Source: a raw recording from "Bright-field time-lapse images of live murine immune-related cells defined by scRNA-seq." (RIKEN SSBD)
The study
The depositors filmed single live mouse cells in bright field, then isolated them with an automated cell picker and profiled them by single-cell RNA sequencing, which gave each cell its type. One set covers three cell lines (T cell, leukemia, hematopoietic progenitor); the other covers primary blood CD4+ T, CD8+ T and B cells.

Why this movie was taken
It is one of many recordings in a collection pairing label-free movies with sequencing-based cell types, and was not chosen for a particular event. This cell was typed as the leukemia line; the exact line is not named. The three lines were imaged as a mixture (inferred from the file name). Nikon Ti2-E, 20x objective, one focal plane, no fluorescent marker: grey level is optical contrast and depends on focus. 30 frames, 1 min apart, 0 to 29 min. The field is a 32 x 32 µm crop, apparently re-centred on the cell in each frame (inferred), so travel across the dish cannot be read. Frames were enlarged 4x, to 0.08 µm per pixel, with fixed contrast; none dropped or averaged. No treatment is recorded; medium, temperature and substrate are unknown.

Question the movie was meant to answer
No specific question is stated for this movie; what can be seen of the cell's outline, internal texture and their changes, if any, over 29 min?

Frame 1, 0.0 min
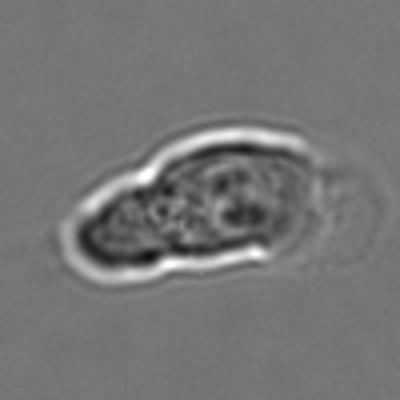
This is a single mouse leukemia cell, a blood-lineage cell whose shape is set by the actin–myosin cortex under its membrane. In motile leukocytes generally, branched actin pushes a thin sheet forward while myosin contracts the rear, with the nucleus and organelles carried between. No treatment is recorded, so the movie probes spontaneous behaviour: whether the cell holds, reverses or loses its shape over 29 min.

The cell is already strongly polarised. Its thick body is about 20 µm long and 10 µm across at its widest, and from the broad end spreads a faint, flat fan lacking the strong edge contrast of the body. That is probably a lamellipodium, too thin to refract much light; a large, soft bleb is less likely, since it would be thicker and sharply rimmed. The opposite end is narrow, rounded and steep-sided, like a contracted rear, and a waist separates it from the broad part. The waist could be a contractile ring of cortex or simply where the body narrows behind the nucleus.

The broad part holds a rounded region with dark patches, probably the nucleus with nucleoli or dense chromatin, and granules or vesicles crowd near the waist. One frame cannot show movement, so the direction of travel is a guess.

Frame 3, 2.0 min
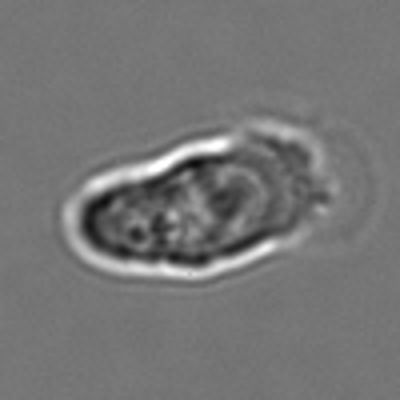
The cell keeps its front–back axis while rebuilding its leading edge within a minute, so the polarity is stable but the protrusion is not. By 1 min the thin sheet has swung round to one flank of the broad end and widened, with short ridges across it. By 2 min it spreads mainly from the tip again, and the flank it had covered now has a thicker, curved rim. Probably actin assembly shifted along the front, and the unsupported part of the sheet folded back as a ruffle or was drawn into the body. This speed and the ridges favour a lamellipodium over a bleb.

The waist is sharp at 1 min and much shallower at 2 min, while the rear has filled out. A lasting contractile ring is therefore less likely; local cortical tension may have relaxed, letting cytoplasm flow rearward. Granules, including one dark, distinct body, now lie farther back, while the probable nucleus stays in the front half. The faint background pattern slides through the crop, so travel can be read if the stage held still: the cell has slipped about 2.5 µm toward its thick end, nearly all in the first minute. A spreading sheet is not yet forward travel.

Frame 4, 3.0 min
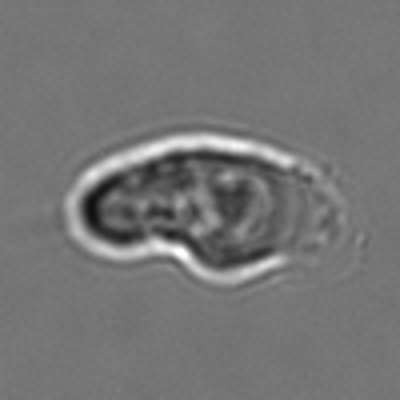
The cell bends along its long axis and rebuilds its front, probably the start of a small turn. The indentation behind the nucleus returns, but on one flank only. That flank was convex a minute ago, while the opposite flank changed from slightly hollow to smoothly arched, and the rear stays about as wide. Paired changes like these fit bending better than a ring squeezing the cell, so the earlier waist may also have been partly a bend. Stronger myosin contraction on the hollow side could do this, as could the front pulling round against an attached rear; label-free images cannot separate the two.

The thick rim on the front flank is gone, and a thin, finely ridged sheet now caps the tip and leans toward the indented side, which suggests actin assembly has shifted that way. The probable nucleus stays in the front half. The distinct dark granule in the rear has faded, either moved or out of focus.

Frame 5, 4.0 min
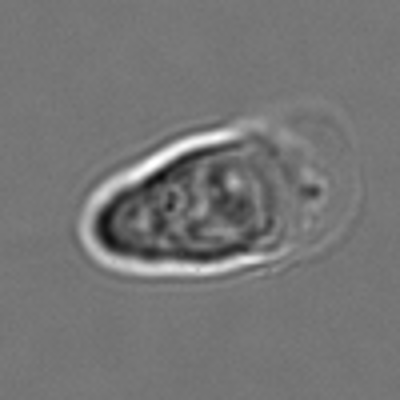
The cell straightens and spreads a broad new sheet, reversing last minute's bend. The deep indentation is gone, and that flank is now nearly straight, while the opposite flank has gone from arched to slightly hollow toward the rear. The sheet has become a smooth-edged fan reaching about 6 µm beyond the thick body, and it leans toward the formerly arched side. My earlier reading of a starting turn toward the indented side therefore does not hold; the bend was probably a passing swing.

Actin assembly has probably shifted across the front again, while tension on the hollow flank relaxed. The thick body is slightly shorter and wedge-shaped, so some cytoplasm and membrane may have been pushed into the fan, but thickness cannot be measured here. Most of the front's ridges have smoothed out, leaving a compact dark spot in the sheet, perhaps a small ruffle or a vesicle. The probable nucleus remains just behind the fan, with granules rearward, so polarity survives.

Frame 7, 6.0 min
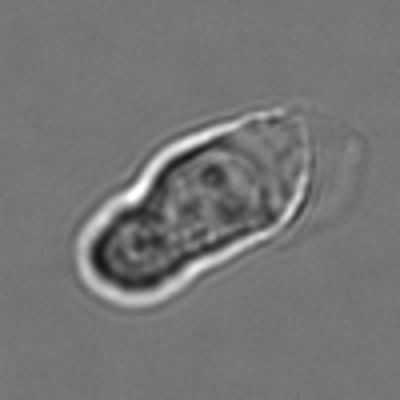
The cell turns by first steering its front, then swinging its body into line. By 5 min the thin sheet has become a point leaning further toward the side it favoured at 4 min. The body bends that way, with that flank sharply notched behind the probable nucleus and the opposite flank arched, a mirror image of the 3 min bend. By 6 min the arch has straightened and the long axis has turned about 20°, so the sheet probably guided a real reorientation this time.

The thick body lengthens from roughly 16 to 20 µm as textured cytoplasm extends ahead of the nucleus to a new, sharp front rim, with a fainter sheet beyond. Cytoplasm has probably filled part of the former fan, though a ruffle could make the same rim.

The notch persists and the other flank is now shallowly hollow too, setting off a rounded rear. Bending alone no longer explains this waist: local actomyosin constriction is plausible again, as is narrowing behind a stiff nucleus. Granules lie in the rear and along the waist.

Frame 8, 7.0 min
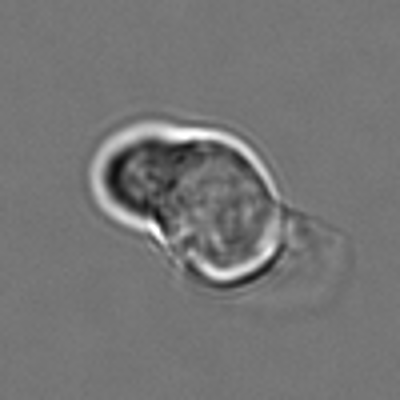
The cell makes its sharpest turn yet, swinging its long axis by about 60° in one minute while keeping front and rear distinct. At 6 min the thin sheet already sat off-axis on the side the cell has now turned toward, so this again looks like actin assembly at the front setting the heading. Against the background pattern the rear dome's centre stays within about 1 µm of its place, as it did from 5 to 6 min, while the front sweeps round. The rear is therefore the pivot, held there by adhesion or simply by its bulk, and the front is the end that moves.

The thick body shortens from about 20 to 16 µm. The textured cytoplasm ahead of the probable nucleus has gone, so it was drawn back or the nucleus moved up into it. A fan still reaches about 5 µm beyond.

The deep notch now lies on the inner side of the turn, and the opposite flank is only slightly hollow. Bending therefore regains weight over a fixed ring. Fine lines across the notch suggest a thin membrane fold or sheet. The nuclear dark spots have blurred, through rotation or focus; dark granules cluster at the waist.

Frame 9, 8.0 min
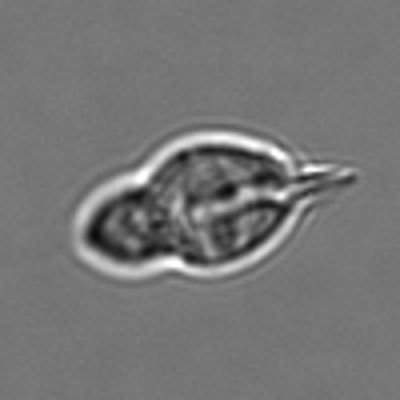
The cell folds its front, swings back and moves on as a whole. Its long axis turns about 45–50° away from the flank that was notched at 7 min, and against the background its centre shifts about 11 µm, mostly toward the new heading. The rear, which had been the pivot, comes along by about 8 µm. The broad fan has become a narrow point about 5 µm long, made of two converging dark edges. The sheet has probably lost its hold on the substrate and folded or rolled up, perhaps as actin assembly narrowed or the edge retracted. A new spike of bundled actin is possible, but paired edges fit a fold better.

Lines from this point run back across the front body, probably creases in the surface membrane, though a grooved nucleus could look similar. They hide the nuclear outline.

At 7 min the fan leaned toward the notched side, yet the body went the other way, so the sheet does not always set the heading as I had suggested. Tension about a held rear would only swing the cell, so the rear probably released too, and the cell crawled or was carried onward. The notch is shallower and the opposite flank more deeply indented, so the waist again fits constriction or narrowing behind the nucleus better than bending.

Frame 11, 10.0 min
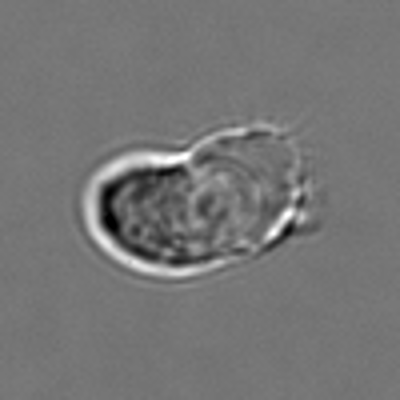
The cell reopens its folded front and spreads it into a broad sheet, but it does not travel steadily behind that front. Against the background it advances about 6 µm by 9 min, then slides about 11 µm back, thick end first, by 10 min, though the sheet still faces the other way. Polarity of shape therefore survives while direction of travel does not follow it. A brief reversal of crawling could do this, as could passive carriage of a loosely attached cell.

By 9 min the point has widened into a wedge between two thick edges. The creases have gone and a rounded, dark-spotted nucleus shows through, so they were probably folds in the surface membrane rather than nuclear grooves. By 10 min the front is about 10 µm wide, and its edge contrast is weak even beside the nucleus. Renewed actin assembly has probably flattened it, but its tip moved back with the body, so it held no firm grip. Part of the rim stays thick, with short spikes beside it, probably a ruffle and small filopodia.

Meanwhile the rear shortens and rounds up to about 9 µm across, probably under cortical tension. The waist becomes a step on one flank, where thick rear meets thin sheet, and the other flank bulges smoothly, arguing against a lasting constriction ring.

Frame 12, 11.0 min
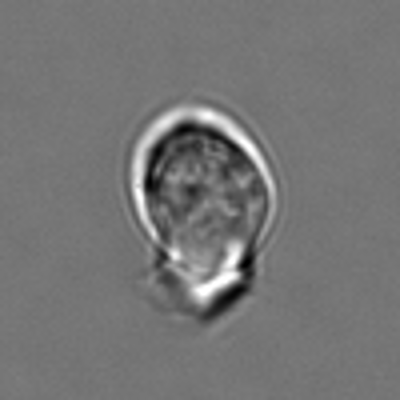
The cell pulls in its broad front and rounds up while its long axis turns roughly 90–100°, if the thin end is still the front. Against the background the body gathers onto the place its rear half occupied at 10 min: the rear edge shifts only a few micrometres, while the cell's centre moves about 9 µm toward that side. The sheet therefore probably lost grip and cortical tension drew its contents back toward the rear. The new thin end lies more than 20 µm from the old tip, so a new front formed after withdrawal is at least as likely as a swing of the old one. It points toward the flank that carried the thick rim and spikes at 10 min, so the ruffled side may have seeded it.

The thick body is now an egg about 13 µm long and 11–12 µm wide, without step or waist. The waist therefore depends on how far the cell is stretched, arguing further against a permanent ring.

At the front remain an angular fold with very strong edge contrast, probably an upturned ruffle, and a faint scrap of sheet beside it. The nuclear outline is lost among dark patches, as the thicker body would cause, though focus may contribute. The smooth, steep opposite end still resembles a rear, so polarity probably survives.

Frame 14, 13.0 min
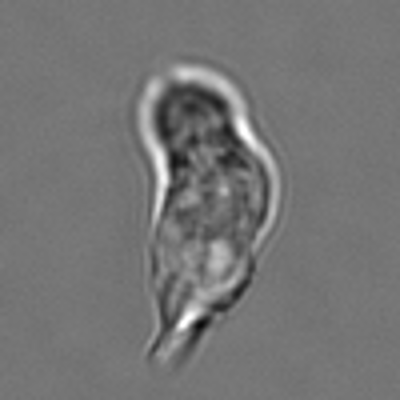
The cell comes out of its rounded state by stretching along the same axis, which supports the view that polarity survived the rounding. At 12 min the steep rear is still a smooth dome. The thin front has rearranged into a pointed, web-like extension about 3.5 µm long on one flank, with a finer spike at the tip. By 13 min that extension is gone, and the body has lengthened from about 14 to 20 µm, so this side protrusion did not set the heading.

The front now tapers into a narrow strip with paired edges, like the folded sheet at 8 min. Against the background the front end moves out by more than 10 µm while the rear shifts only about 3 µm, so the front extended from a nearly stationary rear; a tip tethered while the body pulled away would have stayed put. Protrusion, or cytoplasm pushed forward by rear contraction, could drive this. The shallow waist returns with stretching, again linking it to elongation.

The very bright patches at 12 min, along the border between thick body and thin front, were probably steep membrane folds, since they vanish within a minute. A pale oval near the front at 13 min could be a vacuole, perhaps formed by a closing ruffle, or just a thin region.

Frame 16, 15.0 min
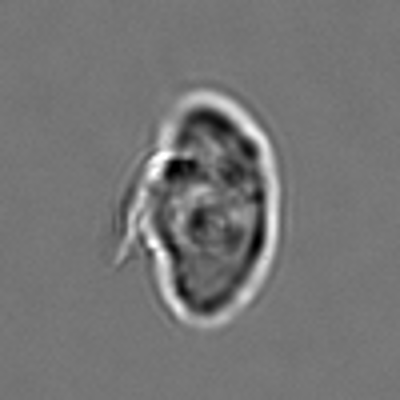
The cell reopens its folded front, then surges forward and loses it within a minute, leaving its polarity in doubt for the first time. By 14 min the narrow strip has become a smooth fan about 3–4 µm beyond the thick body. This repeats the recovery after 8 min and favours a folded sheet. The pale oval has gone, so it was more likely a thin region than a lasting vacuole.

Between 14 and 15 min the whole cell shifts about 12 µm along its axis toward the fan's side, measured against the background, its largest step so far. By 15 min the thick body is an oval about 16–17 µm long, and its former front is as smooth and steep-edged as the rear. Thin membrane now projects only from one flank, as a creased sheet ending in a spike. This sheet lies within a few micrometres of where the fan was a minute earlier, so the old sheet may have stayed stuck while the body slid past it. New actin assembly on the flank is the alternative.

The rounded nucleus, with a dark spot probably marking a nucleolus or dense chromatin, still lies toward the former front, so internal organisation may outlast the loss of the leading edge. The strong dark patch where the flank sheet joins the body is probably a steep fold.

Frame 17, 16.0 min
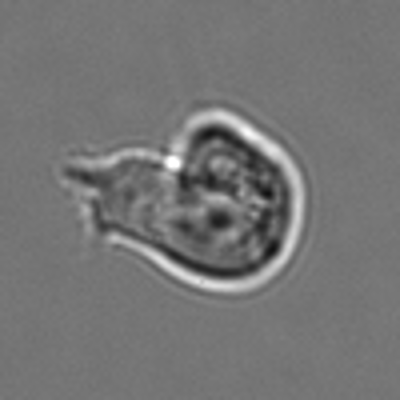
The cell regains a clear front–back axis by extending a broad protrusion from the flank that carried the creased sheet at 15 min, about 75–90° from its former front. The flank sheet was therefore probably the start of a new front, rather than just a sideways fold, although the old front could have bent round and merged with it between frames.

The protrusion reaches about 8 µm beyond the body and contains textured cytoplasm, so it is more than a thin sheet. Actin assembly probably opened it while cortical contraction elsewhere pushed contents in. Its ragged tip, with a dark-edged spike and faint scraps of membrane, suggests ruffles or small folds.

The old front no longer stands out, and the old rear remains as a rounded lobe beside a sharp notch, probably a membrane fold. The probable nucleus, with two dark spots, stays central while granules lie mostly opposite the protrusion, so the interior now matches the new axis.

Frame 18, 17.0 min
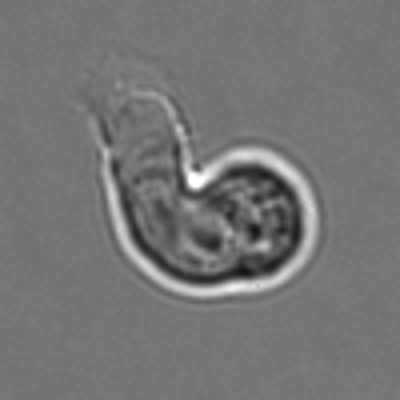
The cell strengthens its new front and bends it about 60° toward the notched flank, so the protrusion begun at 15–16 min has become an established leading edge. The ragged tip and spike have gone. The front is now a column about 6–7 µm wide, with a very faint sheet a few micrometres beyond its last distinct rim, as expected if actin assembly has reopened the folded tip into a lamellipodium.

The notch is now the inner corner of an L-shaped cell, with the outer flank smoothly arched, so bending probably deepened what I had called a membrane fold. A shallow dent opposite, near the rear, also marks a waist, so local constriction or narrowing behind the nucleus may contribute.

The probable nucleus, with its dark spot and pale rim, sits at the bend, while granules fill the rounded rear lobe. Curved bands across the column could be ruffles or creases from bending. The rear lags the front's new direction, and against the background the cell's centre shifts about 4 µm toward the side the front has taken, partly because the column itself extends there. Both fit front-led steering.

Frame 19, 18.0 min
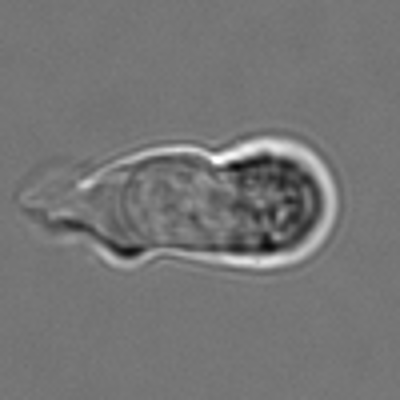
The cell straightens out of its L-shape by swinging the front about 70–80° back into line with the rear, largely undoing last minute's bend. The rear lobe keeps its orientation, so the front did not lead the rear round, and my reading of front-led steering at 17 min does not hold. Against the background the rear lobe's centre moves only about 2 µm while the front end sweeps about 15 µm, so the front is the end that moved. The broad sheet has collapsed into a creased point about 5 µm long, much as at 8 min. It probably lost grip, letting cortical tension straighten the body about a nearly stationary rear.

The deep notch opens to a shallow dent on the same flank, so most of it came from bending. The remaining dent marks where the thick, granule-filled rear meets a front half with a thinner, weaker rim, which is probably flatter.

A large, mottled rounded region bounded by fine arcs now fills that front half, probably the nucleus spread out or moved forward, though surface folds could add arcs. A small new bulge beside the creased front could be folded sheet or a bleb.

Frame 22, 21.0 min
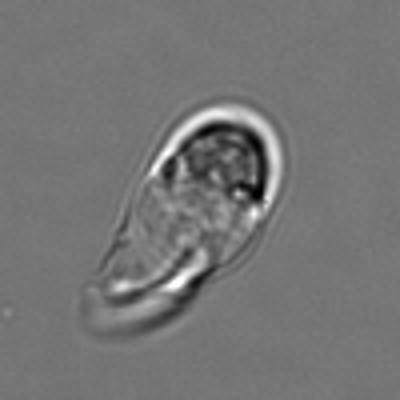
The cell reopens its collapsed front and turns about 65°, front ahead of rear, but slips sideways as it does so. By 19 min the creased point has become a blunt front with a faint fan about 5 µm beyond it, and the small side bulge has gone; meanwhile the cell has shifted about 5 µm sideways against the background. By 20 min the front half has bent sharply to one side, notching the inner flank, while the rear lobe has turned less. By 21 min the rear has come into line and the notch has nearly gone. The order suggests front-led steering, unlike the bend at 17 min.

The sheet probably did not act as a firm anchor, however. Between 20 and 21 min the whole cell moves about 7 µm, mostly across its axis and slightly away from the front, and the front end moves a similar distance. A release of loose adhesions, or drift of a weakly held cell, could have helped bring the rear into line.

At 19 min a round, dark-spotted nucleus shows in the front half, supporting its forward position at 18 min. The front half then loses edge contrast and probably flattens, while the rear stays a thick, granular dome. At 21 min a thick, curved ridge about 10 µm long crosses the front. Its blurred outer lip suggests a lifted ruffle or rolled-back sheet; a bleb is less likely, given the paired folds.

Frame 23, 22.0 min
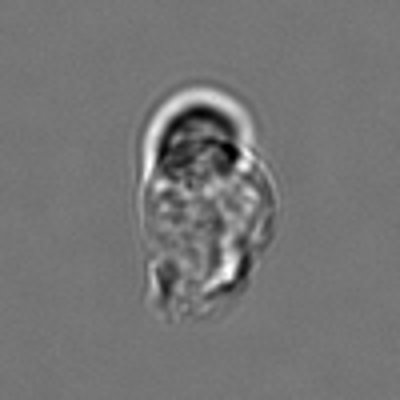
The cell takes apart the thick ridge across its front within a minute, as a ruffle would if it settled or was drawn back into the body. The blurred outer lip has gone, and only two separate steep folds remain, one at each side of the front. Between them lies a weak, finely speckled edge, probably low membrane with small folds. A bleb would more likely have shrunk back as one smooth dome.

The cell also shortens from about 22 to 19 µm and turns roughly 25–30° toward the flank with the larger fold. There a thin, faint-edged margin now bulges out beside the rear, where it was only a narrow border before. Actin assembly may be spreading down this flank, although compression of the shortening body could also push it outward.

The rear remains a thick dome, so polarity survives. Mottled texture now fills the front half, perhaps from recoiled cytoplasm and crumpled membrane, though a focus shift could contribute; the nuclear outline is no longer clear.

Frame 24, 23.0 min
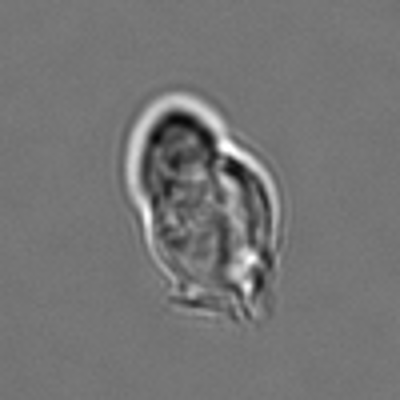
The cell thickens the thin margin along its flank instead of advancing it, so my suggestion at 22 min of actin assembly spreading down that side is weakened. The margin's outer edge lies about as far out as before, but now has a bright, steep rim about 9 µm long, with creases running parallel inside it. The sheet has probably been lifted and folded against the body, or filled with cytoplasm as the cell contracted. A broad bleb would also look smooth outside, but the inner creases fit folding better.

The front swings another 15–20° or so toward this flank, while the cell's length barely changes. Its low, speckled edge becomes a narrow strip with paired edges and a forked point, probably sheet that has lost grip and crumpled.

A notch marks the junction of rear dome and thickened flank, with a shallow dent opposite. The waist has therefore returned without stretching, so elongation alone does not explain it; local contraction or the new fold may contribute.

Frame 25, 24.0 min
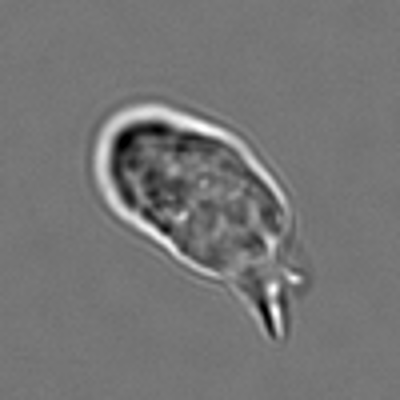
The cell absorbs its folded flank and swings its body a further 25–30° toward that side, the third minute in a row it has turned this way. The creased margin and its deep notch have gone, leaving a smooth, steep outline along both flanks. The margin was probably smoothed out as its membrane and contents were drawn back into the body under cortical tension. The notch at 23 min was therefore mostly the edge of that fold; only very shallow hollows remain, so local contraction need not explain it.

The front is still collapsed. Its forked strip has gathered into a dark-and-bright point about 5 µm long, with a short stub and a faint scrap of membrane beside it, probably folded sheet as at 8 and 18 min. The point lies closer to the old axis than the body does, so the sheet did not lead this turn. It was not a stuck tip lagging behind either: against the background the front end moves about 5–6 µm this minute, while the rear stays within about 2 µm. Since 21 min the cell has been swinging its front about a nearly fixed rear, so the rear is probably the better-held end.

Dark granules gather toward the rear, so polarity survives; no nuclear outline is clear.

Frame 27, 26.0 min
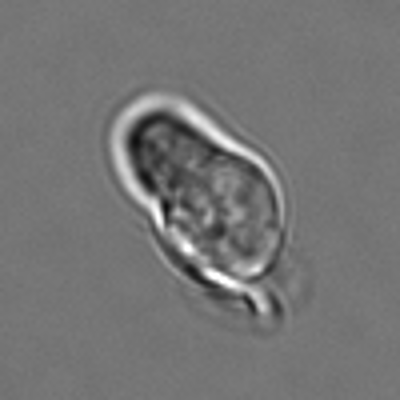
The cell narrows behind its broad front half, then raises a long membrane fold along one flank. By 25 min both flanks are indented, with no side fold and little change in overall length. Local actomyosin contraction, or a soft rear narrowing behind the nucleus, fits this better than stretching or bending alone, so I dismissed contraction too readily at 24 min.

The collapsed tip shortens to a stub of about 3 µm at 25 min, probably drawn inward. By 26 min a paired dark and bright band runs nearly 10 µm along one flank of the front half and ends in a hook beyond it. This is the flank the tip leaned toward at 24 min, so actin assembly or loose membrane has probably shifted there, forming a ruffle. Faint arcs outside it may be thin sheet, though diffraction could contribute.

The three-minute turn has stopped, with the axis swinging back about 10–15°. The thick rear dome persists, so polarity holds. A dark spot in the front half may be nuclear, but no clear outline confirms it.

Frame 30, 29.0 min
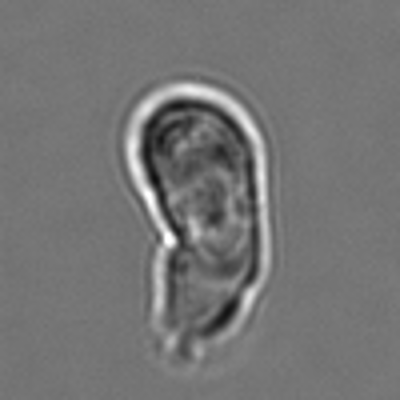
The cell reopens its front, then builds a clear, organelle-poor protrusion and turns about 35° toward the flank that carried the fold at 26 min. By 27 min that fold has opened into a ragged front with creases, fine spikes and a faint sheet, supporting the ruffle reading. The sheet still points away from the eventual turn, so it does not predict the heading.

By 28 min a tapering column extends about 9 µm beyond the granular body. Fine threads at its base are probably retraction fibres or filopodia, and are gone at 29 min. The column then widens and gains a thicker rim, probably as contraction pushes in cytoplasm, while its tip crumples into stubs.

A rounded, dark-spotted region bounded by arcs, probably the nucleus, sits just behind the column. The notch there is one-sided, fitting bending or a fold better than a ring. Against the background the rear dome has stayed within about 3 µm since 22 min, so the front has been probing round a nearly fixed rear without advancing. Over 29 min, polarity is mostly kept or rebuilt while the front repeatedly collapses and re-forms; the cell ends only about 21 µm from its start, after shifts that often exceeded 5 µm in a minute and not always toward its front.

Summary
This leukemia cell behaves like a motile, polarised leukocyte: a thin front, probably driven by actin assembly, extends ahead of a thick, granule-filled rear, probably held by cortical tension. The front is the unstable part. It opens as a faint fan (0, 4, 7, 10, 14 min), narrows into creased points or strips (8, 13, 18, 24 min), and usually reopens within one to three minutes. At 21 min it carries a thick ridge, probably a ruffle, that is gone by 22 min. The body shortens to an egg at 11 min and stretches again by 13 min. The long axis turns repeatedly, by about 60° at 7 min and 65° over 19–21 min. Polarity is least certain at 15 min, when membrane projects only from one flank; a broad protrusion grows there by 16 min. The faint background pattern shows how the cell moved, if the stage held still: it shifted about 11–12 µm in single minutes (7–8, 9–10, 14–15 min), sometimes away from its front, then kept its rear within about 3 µm from 22 min and ended about 21 µm from its start. The forces and molecules are inferred.

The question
The movie answers this partly: clearly for the outline, less so for the interior. The outline changes almost every minute, from a waisted, elongated body with a fan (0 min) to a shorter, notched one (7 min), an oval with a flank sheet (15 min), a thick dome with a folded front (21 min) and a bent body with a column (29 min). The interior shows a rounded, dark-spotted region, probably the nucleus, at 0, 15 and 29 min, usually central or toward the front, with granules mostly rearward. It blurs at 7, 11 and 22–24 min, when thickness, folds or focus could hide it. No division or lasting loss of shape is seen.

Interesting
1. The front collapses and recovers repeatedly, as at 8–10, 13–14 and 18–19 min, and the cell can slide about 11 µm thick end first while its sheet is spread (9–10 min). This could mean poor adhesion, with the sheet folding when its grip fails; slow flow of the medium could carry a loose cell. In fish keratocytes, low adhesion makes protrusion and retraction more variable, although those cells keep a steady shape (PMC3086868). I am fairly sure of the cycle, unsure of the cause. Imaging labelled actin with interference reflection, on substrates of graded adhesiveness, would test it.

2. The sheet's direction predicts turns inconsistently: the body followed at 4–6 and 19–21 min, but not at 7–8, 17–18 or 27–28 min. Several turns (6–7, 17–18, 21–24, 27–29 min) are a front swinging about a nearly fixed rear, so the rear may be the better anchor and real travel may need it to release, as at 7–8 min. Confidence is low, with few turns. Uncropped movies with traction force mapping, at intervals of a few seconds, could test this across many cells.

3. The waist comes and goes, sometimes one-sided with bending (3, 17 min), sometimes on both flanks (25 min). Bending, folds, local contraction and a stiff nucleus may each contribute. The variability is clear, the mechanism is not. Labelled myosin and nucleus, with and without a myosin inhibitor, would separate them.

